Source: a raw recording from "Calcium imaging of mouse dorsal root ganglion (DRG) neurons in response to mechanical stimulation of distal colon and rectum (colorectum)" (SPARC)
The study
The authors record from whole DRGs still connected to the colorectum, ex vivo, to find which sensory neurons respond to mechanical and chemical stimuli there and where they lie in thoracolumbar and lumbosacral ganglia.

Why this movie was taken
It is one of many recordings, not chosen for what it shows and possibly uneventful. It shows the L2 DRG of a female mouse, 18.5 weeks, zymosan group (not explained in the record). VGLUT2 sensory neurons express GCaMP6f (brighter when calcium rises). The stimulus, inferred from the file name, is probably graded colorectal distension, 15 to 60 mmHg; onset times are not recorded. Only a small share of the neurons serve the colon. Top: widefield fluorescence, reduced in size. Bottom: same field, aligned, each spot's rise over baseline relative to its surroundings (black none, white 4%), lightly smoothed; it hides field-wide changes, and movement, focus shifts or debris can light it up; rings or crescents are probably dust. 175 frames, about 0 to 35 s (timing from this mouse's other recordings), one in 12 of 2100 kept, so brief events can be missed. Scale not recorded.

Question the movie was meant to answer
Do any neurons in this ganglion change calcium during the recording, and if so, where and when?

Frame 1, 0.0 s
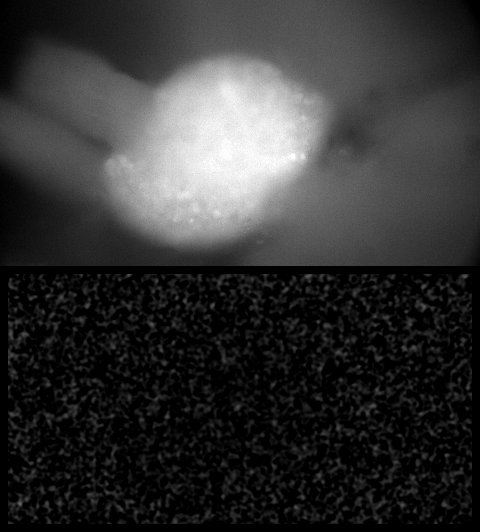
The L2 ganglion sits as a swollen mass of sensory cell bodies on its nerve, with two paler, axon-rich trunks leaving one end; which are roots and which peripheral nerve cannot be told here. Each sensory neuron has one split axon, with one branch running to its target organ and the other to the spinal cord. In colonic afferents, stretch of the gut wall opens mechanosensitive channels at the endings, and spikes travel centrally past the ganglion. Spikes that invade the soma open voltage-gated calcium channels, and calcium binding then brightens GCaMP6f. The experiment probably uses graded distension to ask which somata respond. Most L2 neurons serve other targets such as skin and muscle, so few, if any, should answer.

For now the ganglion looks quiet. Its strong glow is mostly resting GCaMP6f fluorescence summed through many cell layers, and single somata stand out only near its edges, including two especially bright ones at the margin opposite the trunks. Those may hold more indicator or more resting calcium; brightness alone does not show firing. The change map has only fine grain, equally present outside the ganglion, so no neuron is visibly raising its calcium above its surroundings yet.

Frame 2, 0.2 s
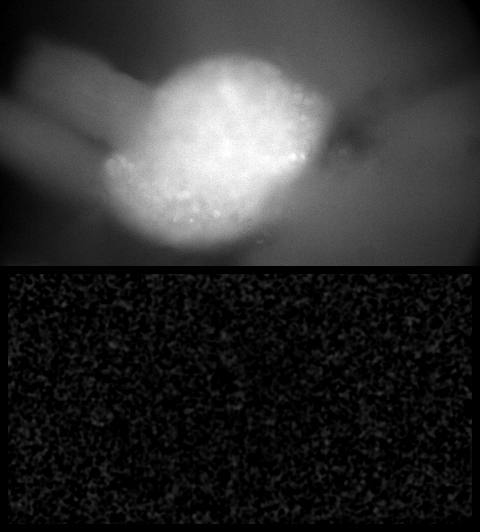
The ganglion stays quiet over these 0.2 s, with no soma raising its calcium detectably above its neighbours. The two bright neurons at the margin keep the same glow and leave no spot in the change map, which so far fits high indicator content or steady resting calcium better than a fresh burst of spikes. The map's grain is fainter than before, but equally so outside the ganglion, so this is noise and not falling neuronal calcium.

GCaMP6f in other neurons begins to brighten within tens of milliseconds of a spike, so a strong burst early in this interval should probably have begun to show in a superficial cell. A single spike, or firing deep in the ganglion under the haze of overlying somata, could still go unseen. Because distension onset is unknown, this silence may simply be baseline and does not show that colonic afferents are absent or unresponsive.

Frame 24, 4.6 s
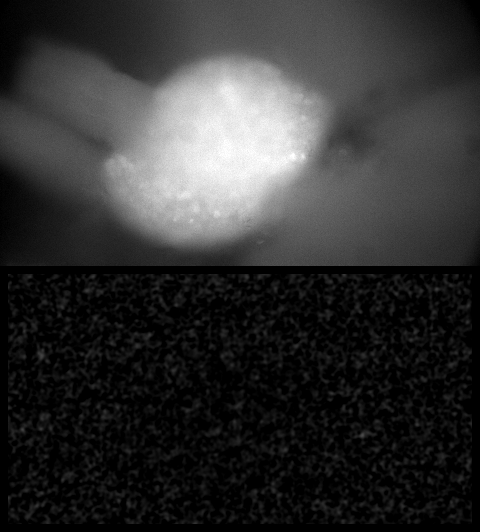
Two neurons may be firing weakly and briefly while the ganglion is still at rest. A compact, soma-sized rise of about 0.5% over baseline lies near the free-margin somata at 2.6 to 3.4 s, and a second, slightly deeper in the ganglion, rises about 0.6% near 4.2 s and is fading by 4.6 s. Each sits on the most likely place for a soma and is among the strongest spots in the ganglion while it lasts, but both are only just above the grain, so firing is possible and not established. The two bright marginal neurons keep their glow without a matching signal, and a faint fleck at 4.6 s lies beyond the ganglion, where no somata are visible.

The ganglion has not moved detectably so far, whereas inflating the colon would probably tug on its nerve. In other neurons, GCaMP6f signals from a spike train outlast the spikes by several hundred milliseconds, and slowly adapting colonic afferents keep firing while the wall is stretched. No soma holds such a rise, so distension has probably not begun, and any firing here would be spontaneous.

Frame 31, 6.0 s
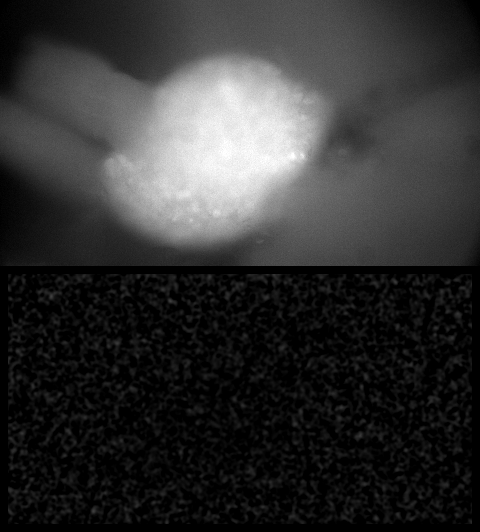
The ganglion has just been pulled slightly toward the trunks and is held there, probably because the colon is being distended. The shift comes at 5.0 to 5.4 s, is only about a tenth of a soma diameter, and stays steady to 6.0 s. Two other distension recordings of this ganglion show it displaced in four holds of about 5 s each, and a published protocol for this kind of preparation inflates the colorectum in 5 s steps [PMC6513768]. A shift that begins abruptly and is held therefore suggests the first pressure step better than bath flow does, although no pressure was recorded.

The neurons do not visibly answer yet. The faint rise in the deeper soma seen near 4.2 s has faded, no other soma brightens clearly, and the two bright marginal neurons leave no spot in the change map. A weak patch at 5.0 to 5.2 s lies just outside the ganglion, beside the trunks, at the moment of the shift, so a moved tissue edge explains it better than firing. A low first step may be below threshold for most colonic afferents, and their calcium may still need time to build.

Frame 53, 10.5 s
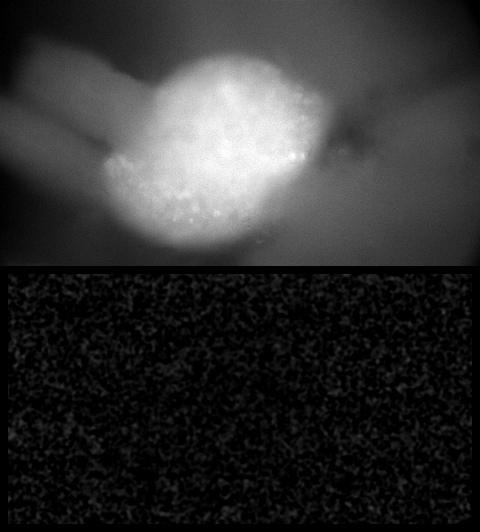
One neuron just inside the margin, on the side toward the trunks, raises its calcium clearly, and a second answers more weakly. The first rises from about 6.0 s, lingers near 1% over baseline at 6.6 to 6.8 s, peaks just under 2% at 7.2 s and is lost by about 8.4 s. Spikes probably came slowly and then faster, so calcium entry outran clearance before the burst ended. The second neuron, near the free-margin somata, rises about 0.7% at 7.4 to 8.1 s, in the same place as its doubtful rise near 3 s, and perhaps flickers again near 10 s. The two bright marginal neurons stay dark, which argues against movement.

The first burst begins about 1 s after the pull of 5.0 to 5.4 s and ends while that pull is still held; the ganglion relaxes slightly only near 10 s. A rapidly adapting response to stretch could look like this, but so could spontaneous firing. The same soma also brightens in a recording where fluid flows along the colonic lining, starting before the tissue moves there, and is silent in another distension recording. That makes a real neuron likely and a stretch response doubtful.

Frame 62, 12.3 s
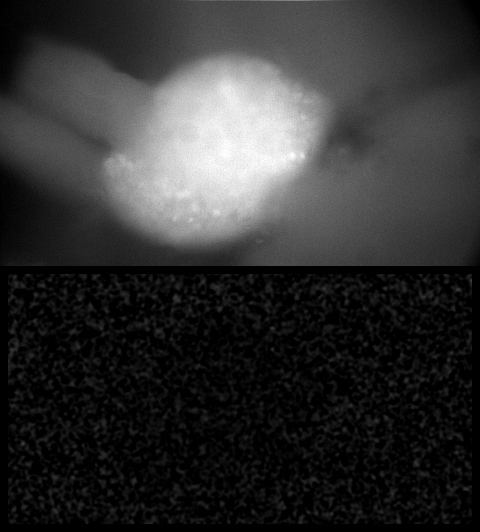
The ganglion is pulled toward the trunks a second time, farther than before, with no strong neuronal answer yet. After relaxing slightly near 10 s, it moves again from about 11.4 s and by 12.3 s lies roughly a sixth of a soma diameter from its starting place. Two pulls about 6 s apart, the second larger, fit rising pressure steps better than random bath movement.

The deeper neuron that may have fired near 4.2 s shows another weak rise, about 0.5%, at 11.0 to 11.8 s. It begins slightly before the new pull and is close to the grain, so stretch cannot be credited with it. No other soma brightens clearly, and the two bright marginal neurons keep their steady glow.

The neuron toward the trunks that fired at about 6 to 8 s stays silent through this second pull so far. If it were a colonic afferent driven by the first, weaker step, a stronger step should probably drive it too. Spontaneous firing therefore becomes the better reading, though the step is young and sparse spikes could be hidden by haze from deeper somata.

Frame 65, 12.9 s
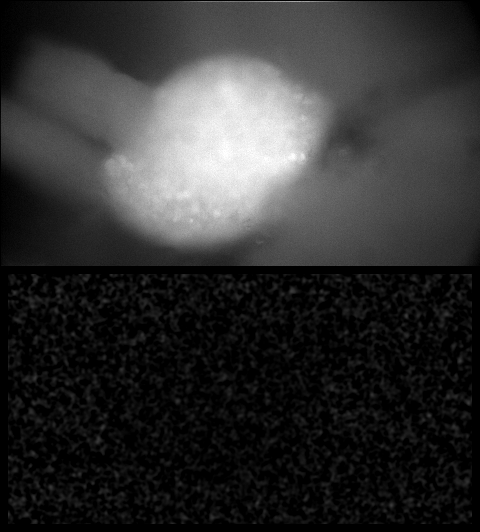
The ganglion stays displaced toward the trunks, by about a sixth of a soma diameter, and its superficial neurons stay quiet from 12.3 to 12.9 s. No soma raises its calcium clearly above its neighbours, including the neuron toward the trunks that fired at about 6 to 8 s and the neuron near the free-margin somata that answered weakly after it.

The pull that began near 11.4 s is held and does not spring back, as expected of a maintained distension step and less so of a brief contraction. A low-threshold muscular afferent responds at every pressure step by definition [PMC6513768], and one with a superficial soma should by now probably be firing. None is visible, so such neurons are probably absent from the layer in focus, too deep or too weakly driven. The change map holds only grain that does not persist in any one place, so the small movement is not producing false signals over the somata.

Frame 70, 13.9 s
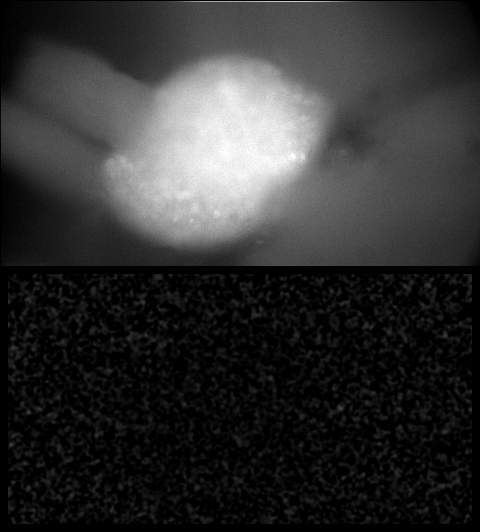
The ganglion's neurons give no clear answer to the second pull, which is still held from 12.9 to 13.9 s. No soma raises its calcium convincingly, on the side toward the trunks or beside the two bright marginal neurons, and the faint flecks in the change map are no stronger than the grain outside the ganglion.

About 2.5 s have now passed since that pull began near 11.4 s. Colonic afferents are mostly slow C and Aδ fibres, but over the few centimetres from gut to ganglion their spikes should probably arrive within a few tenths of a second, and GCaMP6f follows quickly. A strong, prompt response in a superficial soma should therefore have appeared. If this is a distension step, it is below threshold for the visible cells, or colonic neurons here are few, deep or firing too sparsely to see. Tracing in mice labels distal-colon neurons mainly in L6, with fewer in T13 to L1 and L2 not listed [PMC11263295], so scarcity in this ganglion would not be surprising.

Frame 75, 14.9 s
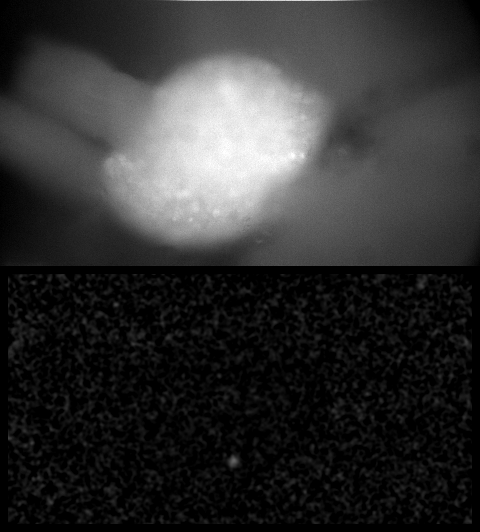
The neuron near the free-margin somata is firing more strongly than before. Its calcium is at baseline at 14.3 s, begins to rise at about 14.5 s, reaches about 0.7% by 14.7 s and about 1.3% at 14.9 s, all in one soma-sized place. A burst of spikes invading the soma would do this: each spike admits calcium through voltage-gated channels, and when spikes come faster than the cell clears calcium, the GCaMP6f signal builds up. It is the same place that rose weakly at 7.4 to 8.1 s and perhaps near 3 s, so this neuron fires repeatedly. The neuron toward the trunks that fired at about 6 to 8 s stays silent.

The ganglion has been held displaced since about 12 s and does not move anew as the calcium rises, and the two bright marginal neurons stay dark in the map. That favours calcium entry over displacement. The burst starts about 3 s into the second pull, so it is not a prompt answer to stretch onset. Firing that builds during maintained stretch is possible, but a cell that also rose outside the pulls more probably fires spontaneously.

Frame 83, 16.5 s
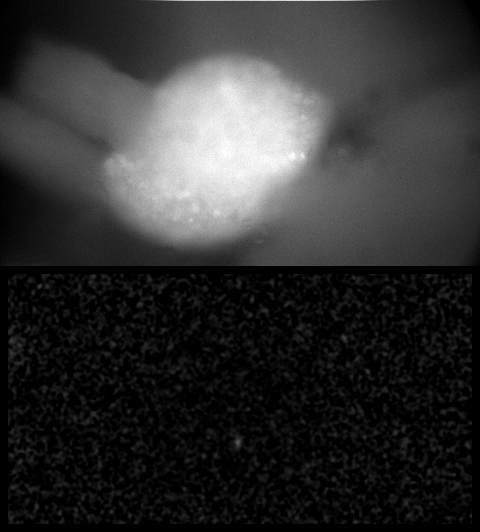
The neuron near the free-margin somata has ended its burst, and the deeper neuron close by is active in its place. The first peaks at about 1.6% near 15.1 s, halves by 15.5 s and is almost gone by 15.9 s. It falls silent while the second pull is still held, which fits a short burst followed by calcium clearance, not sustained drive by stretch.

The deeper neuron rises from about 15.3 s while the first is still bright, so one drifting particle cannot explain both. It dips to about half its height at 15.9 to 16.1 s without fully fading, then reaches about 0.9% at 16.5 s. Two short bursts could do this. It sits where weaker rises appeared near 4.2 and 11.3 s, so it too seems to fire repeatedly. The two bright marginal neurons stay dark, again arguing against movement.

Between 16.3 and 16.5 s the ganglion eases part of the way back, about 5 s after this pull began, as if a pressure step had ended. The deeper neuron was already rising, so the release did not start it. Coupling through satellite glia, shared input or coincidence could explain why the two neighbours follow one another.

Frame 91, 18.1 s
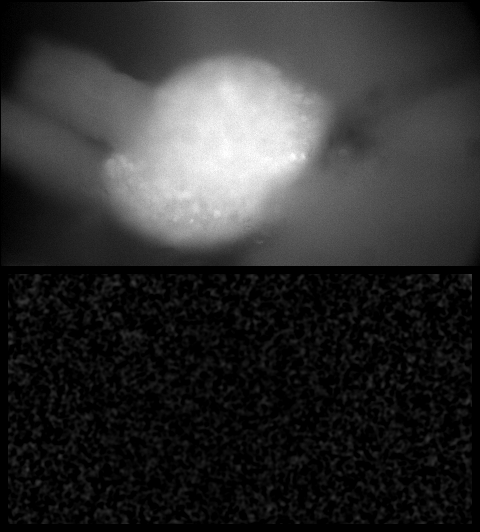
The deeper neuron's burst ends just as the second pull is let go, and a third pull follows. Its calcium falls from the 16.5 s peak, is faint at 16.9 s and lost in the grain by 17.1 s, as calcium is pumped and buffered until GCaMP6f falls below detection. A weak signal needs to decay only a little to vanish, so true recovery may be longer. Its neighbour near the free-margin somata had stopped earlier, while the pull was still held. One neuron stopping before release and one starting late in the hold gives no common relation to the stretch, so spontaneous bursts remain the simpler reading.

The ganglion rests partly relaxed from 16.5 to 17.7 s and then moves again at 17.9 to 18.1 s, toward the trunks and at least as far as before. This third pull, about 6.5 s after the second, strengthens the case for a stepped distension. A diffuse patch along a trunk's edge just outside the ganglion at 17.9 to 18.1 s appears as the tissue moves, so it is more likely a displaced edge than axonal calcium. No soma shows a convincing new response yet.

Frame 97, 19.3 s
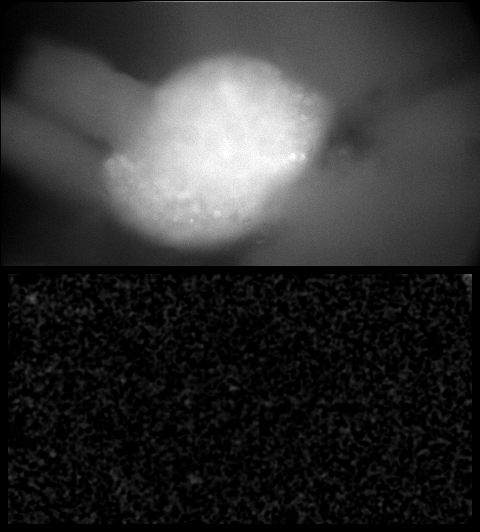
A soma-sized spot among the free-margin somata is brightening as the third pull is held, and it is a possible response to stretch. It emerges at about 18.1 to 18.3 s, with the shift itself, stays in one place near 0.6%, and reaches about 0.7% at 19.3 s, when it is the strongest spot in the ganglion. A slowly firing afferent could produce such a plateau. It lies beside, and not squarely on, a bright resolved soma, so a small tilt that changes how that soma overlaps its surroundings could also light it. The two bright marginal neurons and the neurons that fired earlier stay dark.

The ganglion is held about a fifth of a soma diameter from its starting place, slightly farther than in the second pull. The signal at the outer edge of one trunk, far from the ganglion, builds from 18.9 s where no somata are visible. A moving trunk edge explains it better than calcium in axons, whose activity should spread along the fibres. Whether the spot among the free-margin somata lasts as long as the pull will help to tell firing from displacement.

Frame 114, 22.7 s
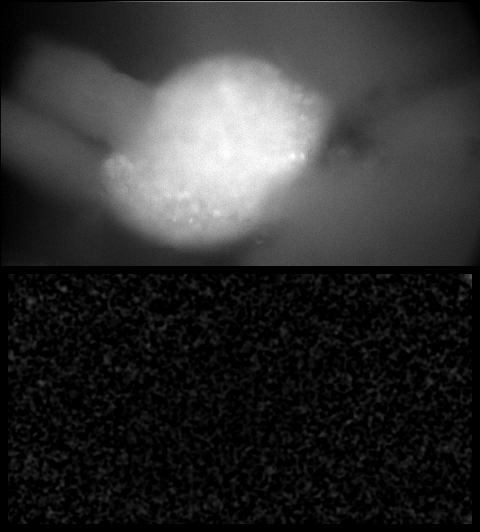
A neuron beside the two bright marginal ones is now active, while the candidate among the free-margin somata has faded. The new rise begins at about 21.7 s, peaks near 0.7% at 22.1 s and remains at roughly 0.5% at 22.7 s. It sits on a resolved soma about two cell widths from the bright pair, which itself stays dark. In a recording with fluid flow along the colonic lining, the same soma brightens strongly, so a real neuron is likely. It starts almost 4 s into the third pull, so it is not a prompt answer to stretch onset.

The candidate among the free-margin somata peaks near 0.8% at 19.5 s, is still visible at 20.5 s, and is lost by about 21.5 s although the pull is still held. Displacement alone should have kept it lit, so an adapting or spontaneous burst is possible, but a slow change in tilt is not excluded.

The weak signal at the trunk's outer edge lasts through most of the hold without spreading along the fibres, which favours a displaced edge over axonal calcium. The neurons that fired near 15 to 16.5 s show no clear new burst.

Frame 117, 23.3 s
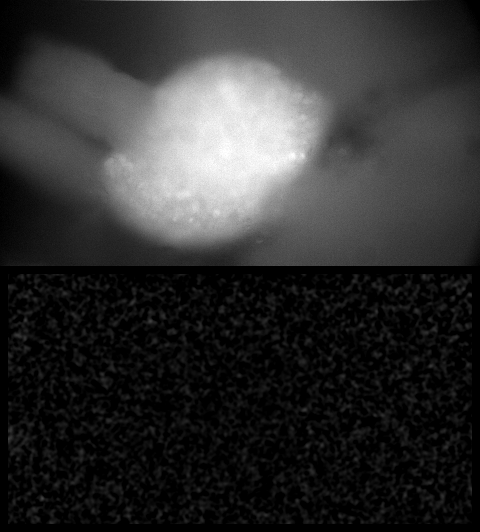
The neuron beside the two bright marginal ones keeps its calcium raised, at about 0.5%, from 22.7 to 23.3 s. The signal has dipped slightly since its 22.1 s peak but is still the strongest in the ganglion, so the cell is probably still firing, or firing again before it has cleared its calcium. The neurons that fired earlier stay near baseline, and the two bright marginal neurons keep their steady glow.

The ganglion springs part of the way back between 22.7 and 22.9 s, about 5 s after the third pull began, as if another pressure step had ended. The active neuron's calcium does not fall with the release, as it probably would if held stretch were driving its spikes, although clearance takes time. It also does not jump with the movement, which argues against a displaced edge. Faint patches along the trunks' far ends at 22.9 to 23.1 s weaken by 23.3 s and do not travel toward the ganglion, so tissue movement explains them better than axonal calcium.

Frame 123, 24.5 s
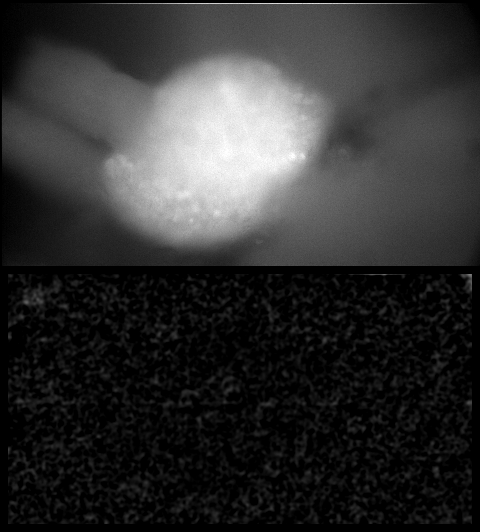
The ganglion is pulled abruptly a fourth time, farther than in any earlier pull, just after its last active neuron falls quiet. The neuron beside the two bright marginal ones shows a second, similar rise at 23.5 to 23.7 s and is back near baseline by 24.3 to 24.5 s, before or with the new pull, so this movement did not cause it.

Between 24.3 and 24.5 s the whole preparation jumps toward the trunks, by about half a soma diameter from its starting place at first. Pulls at about 5, 11.4, 18 and 24.4 s, each larger than the last, match a four-step graded distension better than spontaneous contraction or a bump. If so, this is probably the highest pressure, the one most likely to recruit high-threshold afferents.

No soma raises its calcium with the jump. The faint arcs over mid-ganglion are crescents and not filled, soma-sized spots, and probably mark dust left behind as the tissue moved. A patch at the far end of one trunk appears at the same moment without spreading, so a moving trunk explains it better than axonal calcium. Slower C-fibre spikes may not show yet.

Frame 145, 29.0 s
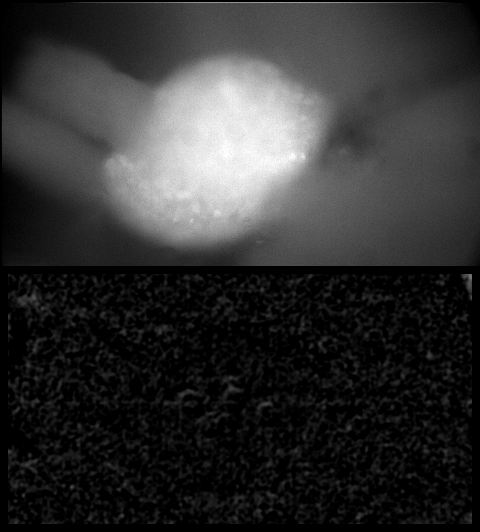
The ganglion's neurons give no visible answer to the fourth and largest pull. Through 29.0 s no soma raises its calcium above its neighbours, and the neurons that fired earlier stay silent, including the one beside the bright pair and the candidate among the free-margin somata. Slow C-fibre spikes and the GCaMP6f rise have now had more than enough time to appear. If this is the top pressure step, no superficial neuron here behaves as a high-threshold colonic afferent, and none of the earlier active cells keeps responding as pressure rises.

The tissue is held about two-fifths of a soma diameter from its starting place. The crescents over mid-ganglion persist, as expected when it rests displaced against fixed dust, and the patch at the trunk's far end persists without spreading. Faint flecks come and go just outside the trunk-side margin. All look more like displaced edges than calcium in somata or axons.

The candidate among the free-margin somata does not light up during this larger displacement, so simple sideways movement becomes a weaker explanation for its rise in the third pull. Colonic neurons in this layer are probably few, deep or weakly driven.

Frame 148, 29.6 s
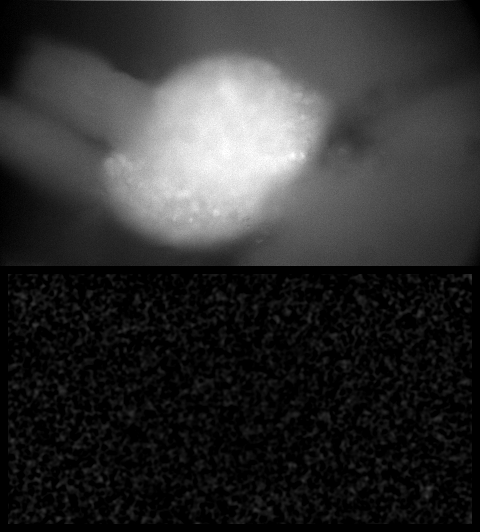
The ganglion springs back from its fourth pull, and its neurons stay quiet as it does. The displacement holds through 29.4 s and falls by more than half in the next 0.2 s, leaving the tissue slightly short of its starting place. The mid-ganglion crescents and the patch at the trunk's far end are lost with it at 29.6 s, which supports reading both as products of displacement and not calcium in somata or axons.

The hold lasted about 5 s, as did the earlier ones, and ended abruptly. Four pulls of similar length and growing size, each followed by release, make graded distension of the colon the most likely cause, although the pressure itself was not recorded. The residual displacement could mean that the gut or nerve has not fully recoiled. No soma raised its calcium detectably during this pull, and none does so at release, though 0.2 s is short for slow C-fibre spikes to register. If this was the strongest step, it did not strongly and persistently drive any superficial neuron here.

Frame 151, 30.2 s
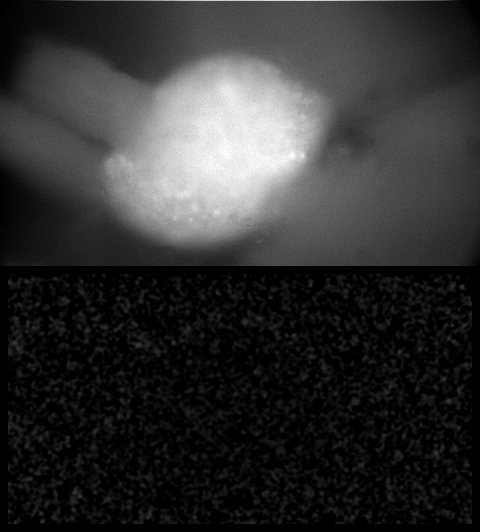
The ganglion's neurons stay quiet from 29.6 to 30.2 s, so the release of the fourth pull has drawn no detectable calcium response from superficial somata. About 0.6 to 0.8 s has passed since the tissue sprang back between 29.4 and 29.6 s. That should probably be enough for slow C-fibre spikes from the gut to arrive and for a strong burst to begin brightening GCaMP6f. The neurons that fired earlier stay silent, and the two bright marginal neurons add nothing to the change map.

A very faint patch at 30.0 to 30.2 s lies where the edge of one trunk meets the ganglion, away from any resolved soma. The tissue is still settling back slowly toward its starting place, so a moving edge is likelier than axonal calcium. Neither the hold nor the release strongly drove visible neurons here; weak or deep firing could still be hidden.

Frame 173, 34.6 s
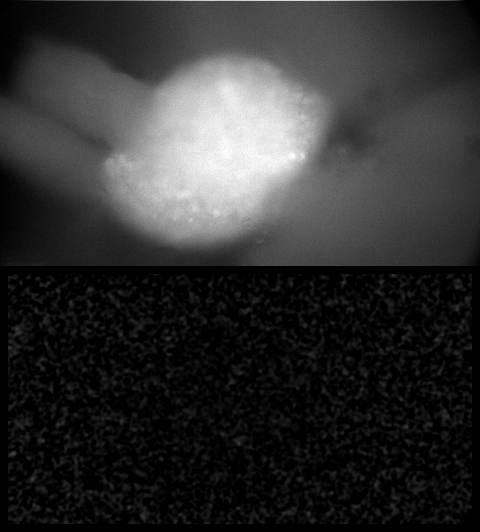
The ganglion's neurons stay mostly quiet from 30.2 to 34.6 s, but the deeper neuron that burst at 15.3 to 16.9 s probably flickers again. It rises by about 0.6% at 31.0 to 32.0 s and is then the strongest spot in the ganglion, though only slightly above the grain. Its neighbour near the free-margin somata shows an even weaker rise just before, near 31.2 s. A dim fleck inside the ganglion at 34.6 s falls on the deeper neuron too, but barely exceeds the grain. The other neurons that fired earlier and the two bright marginal ones stay dark.

The tissue rests without a new pull, so this activity is probably spontaneous. It resembles the weak rises these two cells showed before the first pull, near 3 and 4.2 s.

About 5 s after the fourth release, a delayed strong response in superficial cells is now unlikely. With the recording nearly over, each active neuron has fired without a consistent relation to the four pulls, and none answered the largest. That fits sparse spontaneous firing better than graded distension, though deep or weakly driven colonic neurons could have responded unseen.

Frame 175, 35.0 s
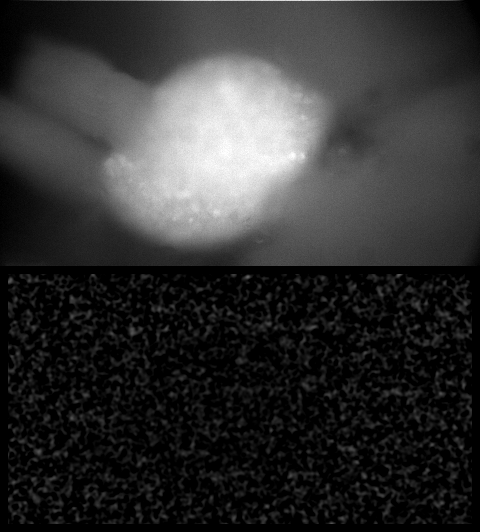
The ganglion's neurons end the recording quiet: from 34.6 to 35.0 s no soma raises its calcium convincingly above its neighbours. The dim fleck on the deeper neuron at 34.6 s is gone by 35.0 s; it could be one more small flicker of that cell or noise. The other neurons that fired earlier and the two bright marginal ones add nothing to the change map. The map's grain strengthens at 35.0 s, but at least as much outside the ganglion as within it. As in the first frame, this is probably because smoothing has fewer neighbouring frames to draw on, so it does not report a general calcium rise.

The recording therefore ends with several sporadically active neurons and four pulls on the tissue, but without a soma that answers those pulls consistently. Few L2 neurons serve the colon, and deep somata are veiled by haze, so this does not show that the ganglion lacks responsive afferents. Recorded pressures and repeated trials would be needed to separate stimulus responses from spontaneous firing.

